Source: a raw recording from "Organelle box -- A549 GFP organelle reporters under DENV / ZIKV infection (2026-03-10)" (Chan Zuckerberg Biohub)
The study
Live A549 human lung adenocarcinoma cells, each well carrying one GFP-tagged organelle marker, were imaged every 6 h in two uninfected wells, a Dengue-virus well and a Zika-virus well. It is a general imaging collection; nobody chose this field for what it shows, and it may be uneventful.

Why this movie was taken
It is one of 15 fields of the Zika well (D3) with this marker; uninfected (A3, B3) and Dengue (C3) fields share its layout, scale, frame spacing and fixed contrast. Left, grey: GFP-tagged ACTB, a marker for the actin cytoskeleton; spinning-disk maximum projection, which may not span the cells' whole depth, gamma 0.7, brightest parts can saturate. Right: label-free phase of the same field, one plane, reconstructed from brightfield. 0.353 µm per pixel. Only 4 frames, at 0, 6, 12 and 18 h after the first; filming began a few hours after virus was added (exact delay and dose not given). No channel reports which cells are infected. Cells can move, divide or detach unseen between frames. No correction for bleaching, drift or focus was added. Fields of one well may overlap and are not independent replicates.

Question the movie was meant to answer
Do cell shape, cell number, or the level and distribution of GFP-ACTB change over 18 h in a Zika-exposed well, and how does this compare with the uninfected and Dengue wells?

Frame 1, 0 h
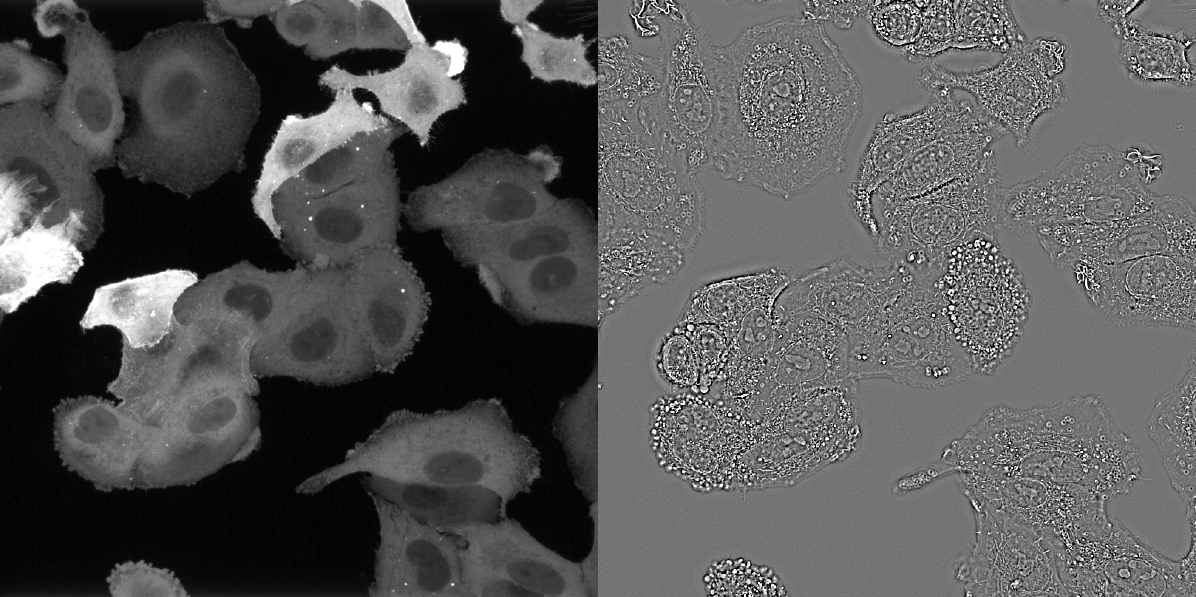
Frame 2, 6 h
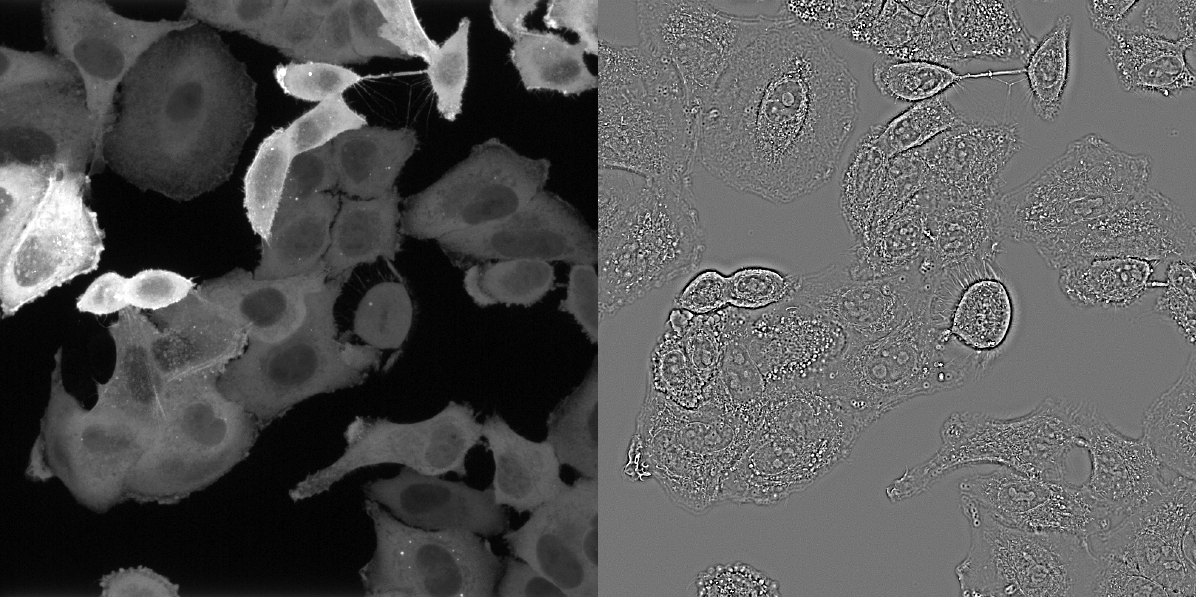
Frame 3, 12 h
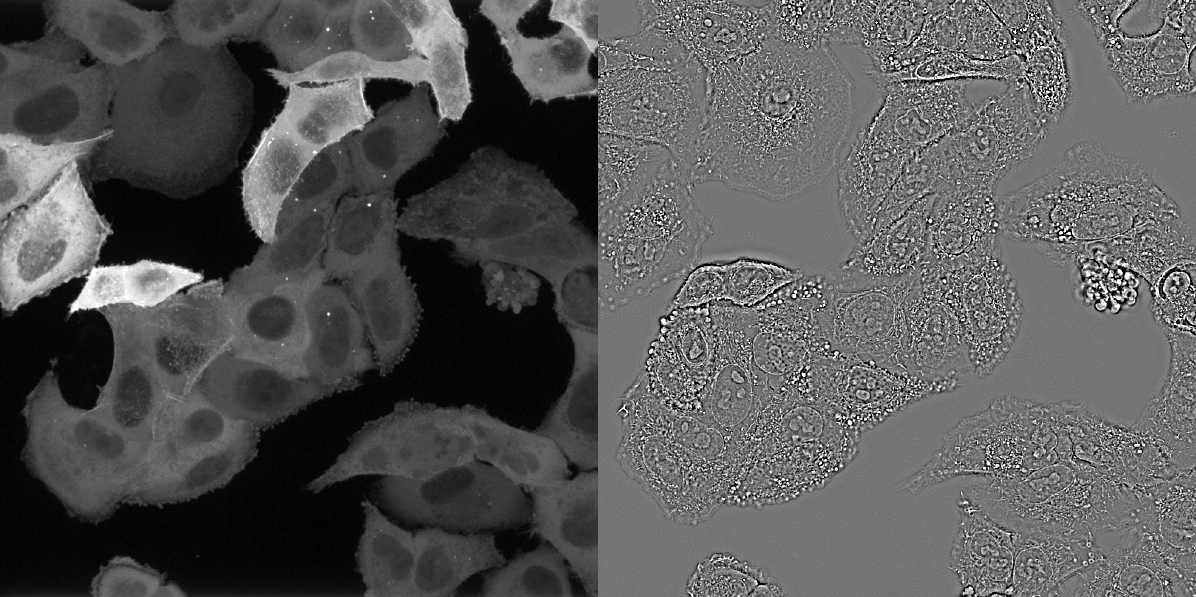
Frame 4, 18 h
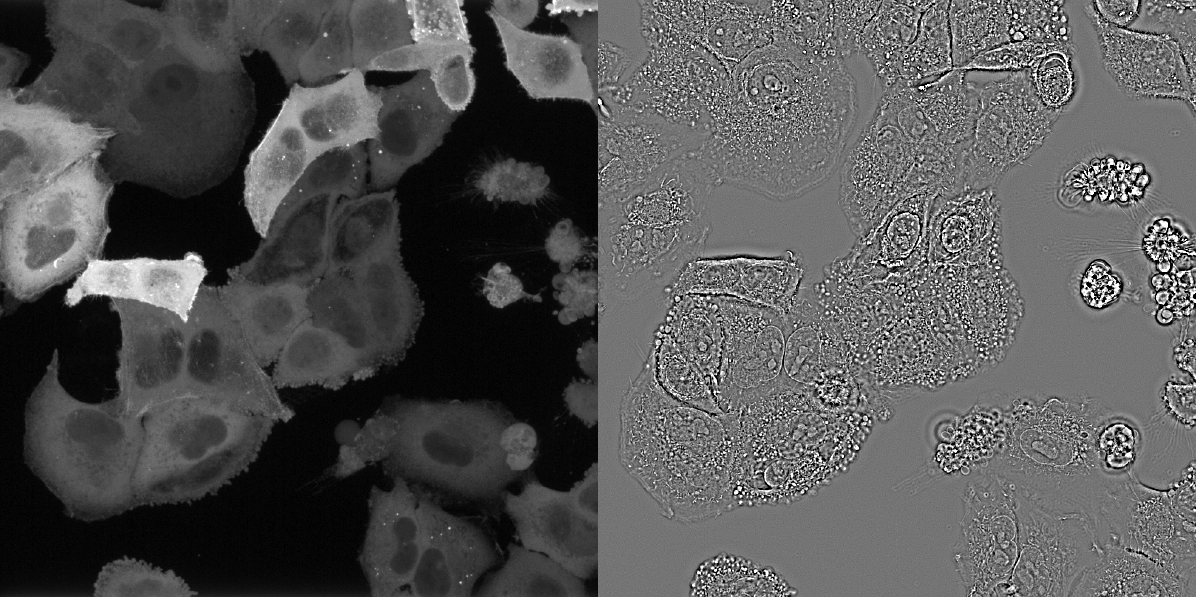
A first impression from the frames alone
Death is clustered and takes both members of two probable sister pairs, while the island survives. Frames: two compact cells linked by a short bridge and a joined pair from the long-tailed cell are present at 6 h. One cell is blebbed at 12 h, and by 18 h both members of each pair, plus the flat cell above, have collapsed. The adjacent island stays attached. Established: sister cells often share timing of apoptosis because they inherit similar protein levels, and a virus entering a parent would reach both daughters. Inference: fate is set by lineage (infection or stress before division) or by local spread. Deaths in pairs suggest the parent's state matters. Kinship is probable only, because divisions fell between frames.

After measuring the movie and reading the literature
Zika-well cells die in one patch; kinship untested
In one corner of a Zika-exposed culture about seven neighbouring cells (five certain) collapse within about 12 hours, including one and probably two likely sister pairs, but so many other neighbours die there too that kinship cannot be shown to be the reason.

What cannot be tested comes first. No channel shows infection or caspase activity, divisions were not filmed, and there is one well per virus. Sister against neighbour concordance needs many pairs; this field offers one secure pair and one probable pair.

What is seen. Between 6 and 18 h a patch at the right of the field collapses with blebbing and retraction fibres in both channels. Seven of 28 hand-listed cells score as dead: five with confidence, two inferred at the image edge. The first reader missed a second flat cell and probably an edge cell. The dead are clustered: 6 of 7 have a dying nearest neighbour (p~0.003). Barring sisters as neighbours leaves p 0.005 with all seven, but 0.034 without one edge cell and 0.056 without both. The field was chosen for its deaths, so these values flatter the effect. Frames are distinct and background steady. The projection cannot create collapse, which the phase plane shows too, but it can confuse overlapping cells.

The pairs. The tail pair is convincing: one parent at 0 h, two joined cells at 6 h with matching GFP, both with broken-up nuclear shadows at 12 h, both collapsed at 18 h. In the bridged pair one member is blebbed at 12 h; the other's later death is inferred, so shared timing is not shown.

Does kinship matter? If seven of eight patch cells die, both pairs die in half of shuffles. Other choices give 0.21, 0.11 or 0.045, so the answer turns on where the patch is drawn and on one edge cell. Non-sister neighbours within 30 µm agree in 4 of 5 cases, but in 5 of 8 within 40 µm and 8 of 18 within 50 µm. A dim cell between the tail sisters lives, which favours lineage. A bridged pair in ZIKV_2 probably splits, one collapsed and one alive, which speaks against it.

Controls. Collapsed cells or remnants occur in 3 of 3 infected fields opened; 0 of 2 uninfected fields show a whole collapsed cell, though one has a dense particle. This fits viral death, known from bulk A549 cultures (PMC9431523), without proving it.

Best reading: a local focus of death containing one or two sister pairs (~55%); lineage-set fate ~20%. Correlated sister death is established for cisplatin with a distance control (PMC6299096) and for A549 under a toxin (PMC6039982). Only the Zika setting would be new, and this field does not test it. The record reports none of this.

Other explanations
1) Lineage-set fate (parent infected or stressed before division, or inherited protein levels), ~20%. For: tail pair concordant with D spared; both tail daughters show abnormal nuclei before collapse; second pair probably concordant; shuffle 0.045-0.11 for some choices of neighbours. Against: 2-3 deaths outside recognised pairs; A and B not in the same interval; the tail pair alone is expected by chance in 0.75 (8 cells) or 0.38 (11 cells) of shuffles; a bridged pair in ZIKV_2 at 12 h with similar GFP (0.215, 0.237; two dim neighbours 0.107-0.118) probably gives one collapsed and one living cell at 18 h. That case is probable only, and the survivor could die after filming. T1 and T2 might be sisters.
2) Local non-viral stress (sparse edge, local medium), ~15%. For: the patch borders empty space. Against: not seen in two sparse uninfected fields. Not excluded.
3) Chance plus selection of a striking field, ~8%: only this field of the six seen shows a patch, and it was picked for it, so the p values are optimistic.
4) Imaging artefact, <2%: frames differ (correlations 0.64-0.68), phase background SD is steady at 3.1, blebbing is visible in both channels. The maximum projection can overlay cells and hide depth, which affects nuclear lobes and cell assignment but not collapse, as the separate phase plane shows it too. The 6 h spacing and the image edge can create false sister or fate links; they are the main weakness.

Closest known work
Nearest: PMC6299096 (opened in passages): colon cancer cells under cisplatin; time-to-death correlation ~0.64 in 93 sister pairs, and unrelated cells at similar distances do not share fate to the same degree. Same question with the proper control; differs in trigger, cell type and continuous tracking. Left as new: only the setting (Zika-exposed A549), and without a test of the idea.
PMC6039982 (opened in passages): A549 cells, yessotoxin; sisters tend to die by the same modality (200 nM: 12 both apoptotic, 11 both necrotic, 2 mixed). Same cell line; a toxin, not a virus.
PMC9431523 (opened in passages): A549 with Zika MR766; impedance falls from about 24 h after infection with cell rounding, and cells are detached by about 60 h. Bulk signal, no lineage.
PMC9093132 and PMC5180086 (search abstracts only): Zika causes mitotic abnormality or catastrophe in neural progenitors; different cells.
PMC5156923 and PMC7150866 (search abstracts only): bystander cell death with hepatitis C and La Crosse viruses; no sister analysis seen.
My searches found no paper on sister-cell death correlation in flavivirus infection; the search covers titles and abstracts of open papers only.

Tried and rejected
Field-wide shuffle as evidence for kinship: rejected, it shows clustering only. Excluding sisters as neighbours and dropping the edge cells: run, and it weakens the clustering to p 0.056. Surviving probable pairs in the main field (bright bridged pair at the top, bright joined pair at the left) and in DENV_8 as support for concordance: rejected, as nearby cells mostly survive too. GFP matching as kinship proof for A/B: rejected, too noisy against neighbours. Phase-texture detector as a death counter: rejected; rough live cells pass it and the uninfected1_4 hit at 12 h is a live ruffling cell. Nuclear lobes as an infection sign: not pursued; lobed nuclei also occur in surviving cells, including one in an uninfected field.

